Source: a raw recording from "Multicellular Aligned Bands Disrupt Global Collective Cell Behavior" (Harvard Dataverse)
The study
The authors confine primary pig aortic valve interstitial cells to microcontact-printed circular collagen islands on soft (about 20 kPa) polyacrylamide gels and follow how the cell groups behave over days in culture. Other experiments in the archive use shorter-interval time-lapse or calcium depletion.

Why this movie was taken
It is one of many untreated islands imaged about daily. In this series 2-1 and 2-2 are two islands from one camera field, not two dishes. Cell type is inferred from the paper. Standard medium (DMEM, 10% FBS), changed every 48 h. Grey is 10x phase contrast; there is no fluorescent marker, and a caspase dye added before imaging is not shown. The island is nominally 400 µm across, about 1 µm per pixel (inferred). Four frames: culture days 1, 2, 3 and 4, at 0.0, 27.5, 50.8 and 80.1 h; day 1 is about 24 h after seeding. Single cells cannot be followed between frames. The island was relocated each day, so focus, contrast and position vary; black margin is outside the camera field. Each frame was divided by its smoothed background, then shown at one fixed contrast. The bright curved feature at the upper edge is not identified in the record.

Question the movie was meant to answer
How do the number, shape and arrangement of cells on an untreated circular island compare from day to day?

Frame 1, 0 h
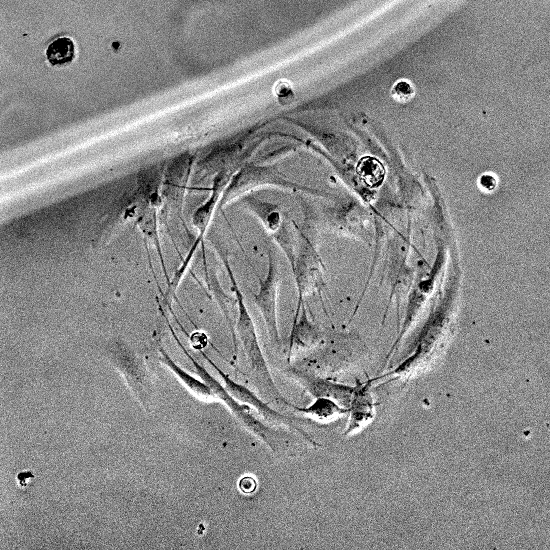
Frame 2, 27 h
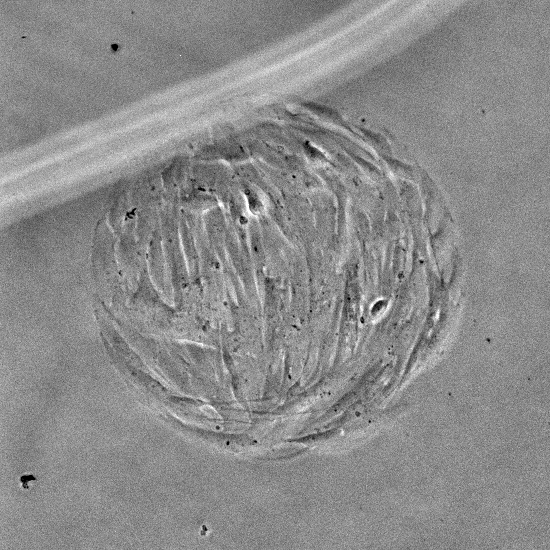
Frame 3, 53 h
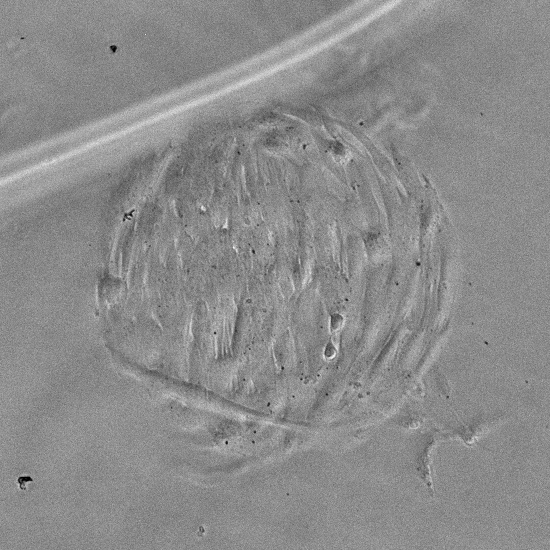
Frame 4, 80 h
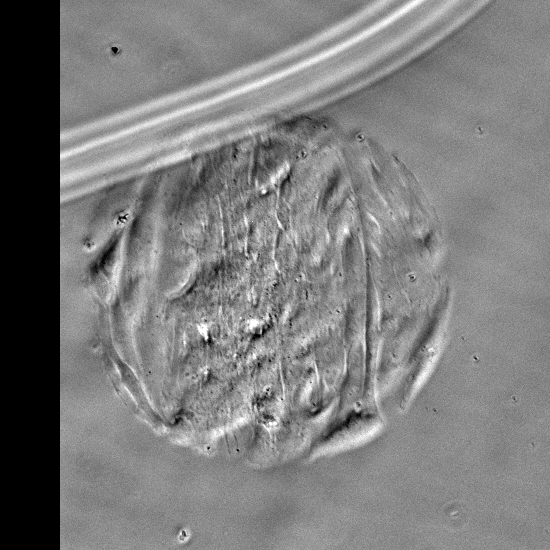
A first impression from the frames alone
The rim fails near the pole, where the interior cell axis meets the edge head-on, while margins parallel to that axis mostly hold. Seen: at 27 h parallel interior cells run into circumferential rim cells near the lower pole. At 53 h the withdrawn band and blurred outer material lie at the lower left and reach toward that pole, with out-of-focus curled material roughly opposite at the upper right. At 80 h the bay and its strands lie at the lower pole, the strands roughly along the cell axis. The left and right margins stay mostly near the old boundary. Established: elongated cells confined in a circle with edge alignment must contain orientation defects, often two near opposite poles, and defects concentrate stress in other spindle-cell layers. Inference: tension along the cell axis pulls perpendicular to the edge at the poles, so alignment may set where the rim detaches. The 53 h band is off-axis, the upper pole is partly hidden, and this is one island.

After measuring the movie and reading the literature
Largest edge gaps open near alignment defects
In three of three other round islands of heart-valve cells, the largest gap in the edge on day 4 lay within 20 degrees of where the cells' parallel alignment had broken down on day 2, but only 3 of all 11 gaps did, and the island first described fits only loosely.

The needed mechanical tests, traction, actin, adhesion and a contractility block, cannot be run here, and two gap-position tests came out null. With those limits, a narrower version of the claim survives.

Spindle-shaped valve cells on a round adhesive disc align along the edge and form a parallel band inside, which must meet the rim end-on at two places. On day 2 all four islands show two +1/2 defects. In the index island they sit at 259 and about 133 deg, so they are not opposite.

In the index island the link is loose. The 53 h withdrawn band is 41 deg from the day-2 axis and 19 deg from a defect. The upper-right curl is 80 deg from any defect, defocused and transient. The 80 h lower bay is 1 deg from a defect, but hand-marked, and a second notch is 54 deg away. No bare gap is detected there, and the opposite pole is hidden.

Three other untreated islands carry the evidence. In 3 of 3, the largest day-4 gap lies 9, 10 and 19 deg from the day-2 axis, stable to how the axis is measured, and 2, 14 and 18 deg from a day-2 defect, against 46 deg by random rotation (p 0.009). Between 72 and 84% of gap area lies within 45 deg of the axis, against 50% expected. The rim was covered on day 2, so alignment came first and collagen was not simply absent.

Against this, only 3 of 11 gaps lie within 20 deg of the axis and 4 of 11 within 20 deg of a defect. Counting gaps equally gives p 0.33, and the first pooled search gave p 0.26, although it missed a visible bay. By day 3 only 1 of 3 islands fits, and 8-2 has a gap 53 deg off axis. The favourable tests are post hoc, uncorrected, and from three islands probably of one run. Focus and contrast change between days and affect gap areas, but background division could not create the sharp bays.

What is seen is a spatial association with the largest gap. That contractile pull at band ends causes it is inferred; death at defects or weak adhesion is not excluded. I give about 60% to alignment influencing the largest gap.

The nearest paper opened, PMC8767198, reviews two defects in a disc of spindle cells; the later gap near one is what remains. Edge peeling and holes near defects are known. The source paper could not be opened; its title concerns aligned bands, and I recall, unchecked, that it mentions detachment at band ends. This is probably a case of known biology.

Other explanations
1) Chance. For: first pooled 53+80 h search p 0.26, 8-2 opposite in sign; all 80 h gaps unweighted p 0.33. Against: largest gap p 0.009, area-weighted p 0.033; cos2 p 0.021-0.040. These are post hoc, uncorrected, n = 3. About 25%.
2) Weak or missing print. The rim was covered on day 2, against absent collagen; weak adhesion is not excluded. About 10%.
3) Medium change, dye addition or handling as trigger. Does not predict a position near defects; may explain the transient defocused material around 2-1 at 53 h (about 25% for that material) and off-axis gaps.
4) Reverse order, gap aligning cells. Against: day-2 axis and defects precede gaps in 3 of 3. About 5%.
5) Focus or relief contrast. Explains part of the 80 h look of 2-1; not the sharp bays in the other three.
6) Defect-localised cell death rather than pull. Caspase dye not shown; untested, not excluded. (Percentages overlap.)

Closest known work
Nearest opened: PMC8767198 (passages). It reviews Duclos et al.: edge-aligned spindle cells in a small disc form two defects at specific positions. Same: the two +1/2 defects seen here. Left as new relative to it: the largest later rim gap lying near one of them.
PMC13274700 (opened passages): fibroblast sheets peel spontaneously from sample edges and contract most along the alignment (abstract). Differs: millimetre slabs, edges usually scored; peeling site not related to defects in a disc.
PMC13469578 (opened passages): simulations, citing MDCK work on soft gels, with holes starting near defects. Differs: epithelial, interior holes.
PMC8478414 (opened passages): fibroblasts on rigid circular patterns, contractility-dependent alignment; no rim failure in passages read.
PMC10778193 (opened passages): same group, spheroids; not relevant.
PMC10334361 (source paper; tried, not opened): same system, aligned bands; possibly states band-end detachment (memory only).

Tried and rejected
Sector occupancy: counted pale cells as empty. First gap search: cos2 0.13, p 0.26; its 53 h largest gaps were 7 (2-1), 15 (26-1), 66 (9-1) and 80 deg (8-2) off axis. It missed the visible 8-2 bay at 80 h and outlined pale cells, so it failed its positive control; its null is reported, not used as proof. Re-tuned 80 h search finds the visible bays in 26-1, 9-1 and 8-2 but was tuned afterwards and cannot score 2-1. First defect test with one 8-2 defect: largest p 0.004, area-weighted 0.004, unweighted 0.12; replaced by the fairer two-defect version, 0.009, 0.033, 0.33. At fine smoothing 8-2 also gives an extra +/- pair. Hand-marked angles were not blind. The 80 h axis in 2-1 (66 deg) was rejected as relief contrast.
Processing: background division and fixed contrast cannot place sharp bays near day-2 defects, but phase focus and the changing contrast affect gap areas and all of 2-1 at 80 h. One frame a day hides when and how each gap opened.

